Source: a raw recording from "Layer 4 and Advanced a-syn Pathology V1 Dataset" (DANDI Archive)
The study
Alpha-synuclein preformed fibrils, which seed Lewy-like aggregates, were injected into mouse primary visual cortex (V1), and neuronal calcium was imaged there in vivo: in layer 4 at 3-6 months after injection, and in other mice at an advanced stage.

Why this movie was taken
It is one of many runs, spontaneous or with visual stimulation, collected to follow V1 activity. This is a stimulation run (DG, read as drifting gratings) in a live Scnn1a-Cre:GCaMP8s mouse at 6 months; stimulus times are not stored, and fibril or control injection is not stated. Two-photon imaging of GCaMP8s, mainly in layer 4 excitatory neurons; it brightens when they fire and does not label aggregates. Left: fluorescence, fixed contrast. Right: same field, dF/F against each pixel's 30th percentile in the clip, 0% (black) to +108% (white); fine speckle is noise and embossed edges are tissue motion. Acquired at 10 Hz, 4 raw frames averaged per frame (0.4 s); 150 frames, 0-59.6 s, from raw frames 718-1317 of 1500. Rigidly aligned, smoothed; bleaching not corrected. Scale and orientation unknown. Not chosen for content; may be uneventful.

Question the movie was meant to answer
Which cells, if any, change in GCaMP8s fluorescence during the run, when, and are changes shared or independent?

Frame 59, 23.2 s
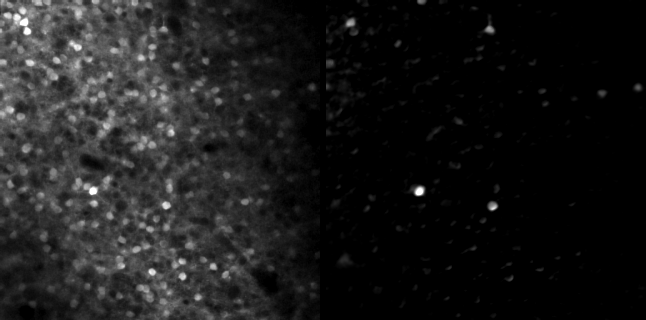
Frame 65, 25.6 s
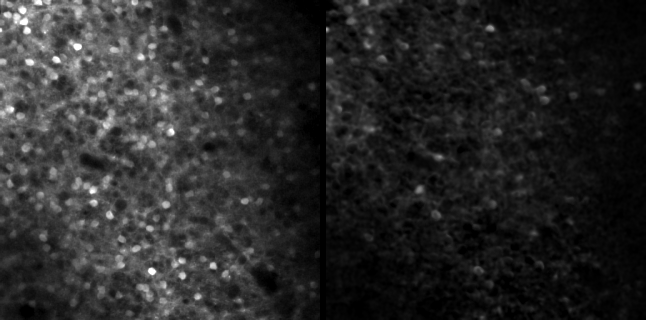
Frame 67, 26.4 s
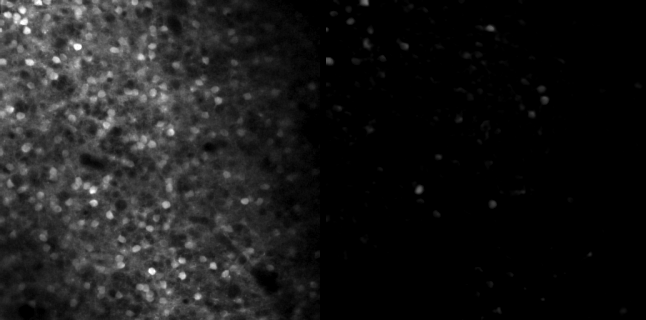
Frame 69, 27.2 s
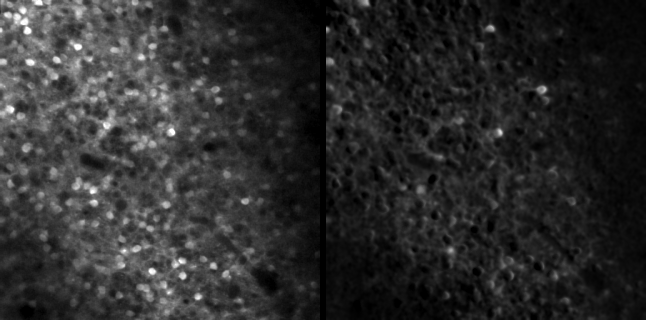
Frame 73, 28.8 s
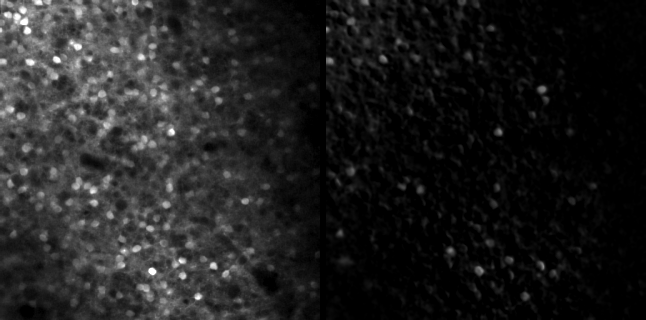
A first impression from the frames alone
Neighbouring neurons swap between brightest and darkest across shared events. Seen: at 22.0 s A is bright while B and C are dark holes in raised neuropil. At 38.8-39.2 s this reverses: A is a dark hole and B is bright, with C joining by 39.2 s. At 56.0 s B and C are dark again and A is modestly raised. A is also dark at 44.0 s while a cell below it saturates, and dark at 49.2 s before reaching the top of the scale by 50.8 s. The dark holes are therefore not a fixed set of inactive or nuclear-dim cells; the same somata alternate. Inference: neighbours may be tuned to different stimuli, or may compete through local inhibition. Limits: all three are raised at 14.0 s, A and B together at 16.8 s, and A and C at 25.6 s, so exclusion is at most partial. A cell that is often active also has an inflated 30th-percentile baseline and reads dark when merely silent, and the plane is shifted at 22.0 and 49.2 s.

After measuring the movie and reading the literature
Two neighbouring neurons alternated briefly, probably by chance
In one minute of mouse visual cortex imaging, one neuron fired at different times from two close neighbours, which makes the silent ones look like dark holes, but nearby cells in five movies were no more opposed than distant ones.

First, what could not be run: stimulus times and the full 1,500 raw frames are unavailable, and the three cells could not be found in the mouse's other runs. Tuning is therefore untested.

Layer 4 neurons in mouse visual cortex are crowded, and neighbours need not fire together. The first reader saw three of them trade places between brightest spot and dark hole. The sequence is there: at 22.0 s A is bright while B and C are black; at 38.8-39.2 s A is black while B, then C, brighten; at 56.0 s B and C are black again. Some frames are plane-shifted (22.0, 44.0, 49.2 s), but 39.2 and 56.0 s are stable.

'Darkest' is partly made by the processing. Hole cells are still about twice as bright as the neuropil, with a median raw change of -3%. A 30th-percentile baseline clipped at zero turns a silent cell black when neuropil rises. With a 5th-percentile baseline hole frames fall from 18, 9 and 15 to 7, 5 and 9 for A, B and C; some remain, because somata rise less than neuropil. Holes lie near the cell's own floor, so silence is shown and suppression below rest is not. The four-frame averaging cannot create alternation lasting seconds (inference), and the 60 s excerpt limits the number of events.

Does A oppose its neighbours? Evidence for: in frames 56-141 A-B is -0.44, as low as only 2 of 89 near pairs, and over frames 51-150 the within-window shift test is passed. Evidence against: with shifts of the full trace p is 0.12, A-B is +0.30 in the first 22 s, and the pair was chosen after viewing. A-C is not significant, and B-C is positive over the clip (+0.52), though near zero in the first 20 s.

A general rule fails. In five movies, 34 of 948 near pairs and 1,140 of 33,265 mid-distance pairs are significantly negative (3.6% vs 3.4%, p 0.79), and reciprocal trace swaps show no near excess in 5 of 5. Against this, 4 of 20 very close pairs in the main movie had r below -0.15, and displayed swaps were commoner near than far in three movies.

The best reading is independent or differently tuned neighbours over shared neuropil (0.86), with one pair that alternated for part of a clip. Published work already reports high local diversity of tuning with weak clustering (PMC4974656) and coherent neuropil (PMC5519560). No paper for this dataset was found. Nothing is left as new.

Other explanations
1) Mutual suppression through local inhibition. For: A-B r -0.44 in the named window (2 of 89 near pairs as low), and competition between differently tuned groups appears in simulations (PMC7618320). Against: pair picked after viewing, full-trace p 0.12, A-B +0.30 in the first 22 s, B-C positive, no dip below own floor, 3.6% vs 3.4% negative pairs near and mid. Spill-over between close cells could hide a weak effect. About 0.06.
2) Plane shift alone. For: 22.0, 44.0, 49.2 s are shifted. Against: 39.2 and 56.0 s are stable; 8 of 14 A holes, 4 of 5 B, 4 of 7 C are in stable frames. About 0.03.
3) Baseline alone. For: hole frames drop by 40-60% with a 5th-percentile baseline. Against: A at frame 99 is still +0.14 where neuropil is +0.34, and B and C truly brighten. A contributor to the look of the holes; about 0.03 as sole cause.
4) Pathology. Injection status unknown and no control identified; about 0.02, untestable.

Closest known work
Nearest: PMC4974656 (opened), layer 2/3 mouse V1: local tuning diversity is high, yet similarity falls with distance (38 um). Same: neighbours may be alike (B-C) or unlike (A-B). Differs: known stimuli, measured tuning, layer 2/3. Left as new: nothing beyond an instance in layer 4-targeted cells without tuning.
PMC5519560 (opened): layer 2/3 V1; neuropil is coherent and more reliable than nearby somata. Differs: no dark-hole display.
PMC5823956 (opened): neuropil subtraction can make negative signals. Differs: the holes here precede subtraction.
PMC7618320 (opened): tuned PV inhibition, with competition in simulations. Differs: no sign-flipping neighbours reported in the passages read.
PMC8643497 (opened): PFF-seeded mice, S1, higher correlations during whisking. Differs: area, striatal seeding.

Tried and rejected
Matching the trio to rec_16239190 and rec_16239187 failed; those two match each other within 3.4 px. Displayed swap counts were higher near than far in main (5/95 within 22 px, 52/2,790 beyond 160 px), other4 and other6; not taken as exclusion because the criterion needs raised neuropil, which is regional, and the trace-based count showed no near excess in five movies. Near trace swaps were below the shift null in main, other6 and other2 and at its edge in other4 and other3; that null breaks shared activity, so I draw only that there is no excess. My first wording, that A and B do not oppose one another, was too strong: windows of 20 s give +0.31, -0.52, -0.40. B-C is not stable either: +0.03 in the first 20 s, and its co-active frames (12 against 6.9 expected) are not significant (p 0.15). Synthetic antagonists (measured r -0.43 to -1.00) were all detected on the whole clip, so a strong lasting antagonism is excluded, a weak or intermittent one is not. rec_16239205 was not opened.

